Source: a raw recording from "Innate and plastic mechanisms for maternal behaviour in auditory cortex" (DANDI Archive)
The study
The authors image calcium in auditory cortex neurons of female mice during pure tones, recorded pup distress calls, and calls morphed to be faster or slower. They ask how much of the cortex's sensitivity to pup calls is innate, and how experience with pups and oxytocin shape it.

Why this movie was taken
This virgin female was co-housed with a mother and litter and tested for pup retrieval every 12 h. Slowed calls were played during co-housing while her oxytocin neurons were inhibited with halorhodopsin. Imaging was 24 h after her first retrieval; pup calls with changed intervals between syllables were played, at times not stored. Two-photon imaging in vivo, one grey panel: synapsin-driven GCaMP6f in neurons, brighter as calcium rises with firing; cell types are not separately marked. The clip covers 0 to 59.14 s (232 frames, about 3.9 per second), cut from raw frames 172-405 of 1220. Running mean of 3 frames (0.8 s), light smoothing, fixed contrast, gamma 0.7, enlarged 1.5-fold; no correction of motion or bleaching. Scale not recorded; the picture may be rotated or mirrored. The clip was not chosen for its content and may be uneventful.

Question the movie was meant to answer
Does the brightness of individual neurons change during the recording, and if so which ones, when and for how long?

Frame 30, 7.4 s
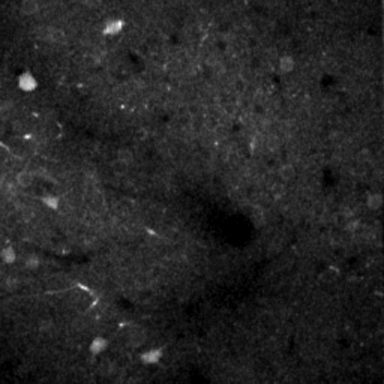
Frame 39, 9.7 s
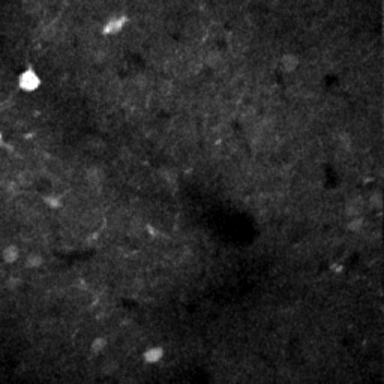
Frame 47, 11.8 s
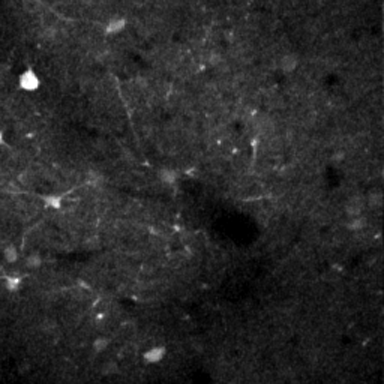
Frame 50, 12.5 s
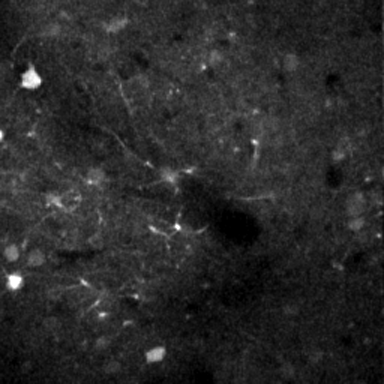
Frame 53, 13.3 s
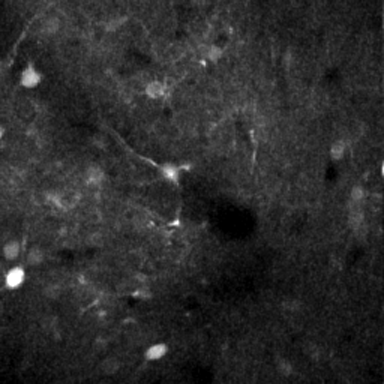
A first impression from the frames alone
The top soma fires about half a second before three separate brain movements. Seen: the top soma's three rises peak or begin near 8.7, 28.4 and 44.3 s. Brain shifts follow at about 9.2, 28.9 and 45 s. At least the first two rises develop while outlines hold still, so they are not caused by the later shift. The jolts near 41 and 56.8 s have no clear rise in this cell before them. Established: auditory cortex receives motor-related input that can precede movement. Inference: the cell could carry a premovement or arousal signal, or a call could drive the cell and then make the animal move. Three pairings may also be chance.

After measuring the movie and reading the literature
A neuron flashed before two brain movements, cause unknown
One neuron in a mouse's hearing cortex brightened before two of five brain movements in a one-minute clip, too few to tell a link with movement or sound from chance, and it stayed silent around ten movements in two other clips.

First what could not be tested: the cause. Call times and behaviour are not stored, and only 232 of 1220 frames are available.

What is seen. The field stays nearly still, then jumps at 9.47 and 29.18 s, with smaller jolts at 40.7, 44.5 and 57.1 s. The top soma brightens severalfold, its processes lighting up while reference cells stay flat, and peaks 0.77 s before the first two jumps. So it leads 2 of 5 movements clearly. At the third claimed pairing, cell and displacement reach half height in the same frame, and a three-frame running mean cannot order them.

Could processing or motion have made it? The running mean blurs timing by one frame, too little for the first two leads. During event 2 the field creeps about 1.5 px and the local match falls, but a similar creep later leaves the cell flat. A depth change cannot be measured. Movement may shape the peak: signal falls with time constants of 0.77 and 1.0 s around the two jumps, against 2.5-3.9 s in quiet decays. The clip is an excerpt, and two events in one minute may not represent the recording.

Is the pairing more than chance? The evidence conflicts. For a link, the cell alone gives p 0.005 under 12 of 20 onset rules and 0.03-0.08 under the rest. A search over all cells, each standardised to its own time-shifted control, still picks it at p 0.005-0.01. Against, unstandardised searches give 0.07 to 0.60. The lag varies from 0.26 to over 2 s; 2 of 6 sizeable rises have no movement, and 2 of 5 movements have no clear rise. In two other clips of the same soma, 0 of 10 movements follow a comparable rise, though the cell is silent throughout. Across six movies of three mice 2 of 150 cells pass p<0.05, fewer than expected. That search is weak: it finds an injected cell leading 2 of 5 movements amid unrelated events in only 7-10% of trials. Every low p value rests on two events, with a window set after seeing them.

Explanation. Chance is likeliest at about 45%. A call driving both cell and movement is next, though published sound-triggered whisking starts at 67-100 ms; then an arousal or premovement signal. All causes are inferred.

Known work. Auditory cortex neurons modulated by whisking and twitches, 6.3% of 6,359, are published in PMC13326863. At most a long lead in one cell would be new. The source paper could not be opened; its record mentions no movement.

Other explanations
(a) SOUND FIRST: a call drives the cell, then moves the mouse, about 22%. For: calls were played; sound-triggered whisking with twitches is published (PMC13326863). Against: published whisking latency is 67-100 ms, not 0.8-2 s; movements at 40.7 and 57.1 s lack a rise. Untested: call times are not stored. (b) AROUSAL OR PREMOVEMENT SIGNAL, about 15%. For: the two largest rises precede motion; standardised search p 0.005-0.01. Against: no fixed lag, 2 of 5 movements missed, none of 10 in sister clips. (c) MOTION OR DEPTH ARTEFACT makes the rises, about 6%. For: creep and falling match in event 2, third rise simultaneous with the shift. Against: processes light up while reference cells stay flat; equal in-plane creep elsewhere gives no rise. Depth cannot be measured from one plane. The rest, about 12%, is unassigned. Probabilities are judgement.

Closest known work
PMC13326863 (opened by passages) is nearest: two-photon imaging of mouse auditory cortex with whisker, body and pupil tracking; 399 of 6,359 neurons (6.3%) modulated by spontaneous whisking, which comes with whole-body twitches; tones trigger whisking at 67-100 ms. Same: single auditory cortex neurons linked to body movement, sound as a possible common cause. Differs: movement measured directly, thousands of events, known sounds; here brain displacement and two clear pairings. Left as new: at most one cell leading movement by about 0.8-2 s, unproven. PMC10499203 (opened, my search terms found nothing on premovement activity): ensembles encode sound and locomotion speed. PMC9905016 (abstract only): sound-evoked body movements explain sound-evoked activity in visual cortex. PMC7318612 (abstract only): depth-motion artefacts. Schneider, Nelson and Mooney 2014 was seen only in a reference list, not opened.

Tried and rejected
My first draft called the pairing 'not real' on one unstandardised best-cell test (p 0.316). The check in a check showed that test to be weak for 2 of 5 events and a standardised version to favour the cell, so that verdict was withdrawn. Library phase correlation failed on a version mismatch and was replaced by windowed cross-correlation. A low-threshold event detector was noisy during motion and was replaced by amplitude-screened rises. In rec_15981215 the 14-cell test gave the top soma p 0.005, but at noise amplitude (largest net change 0.29 x base); not counted as a repeat. UL rose near 8.5 and 39.7 s and b2 near 39.7 s, before movements, but neither shows an excess (p 0.52 and 0.31).

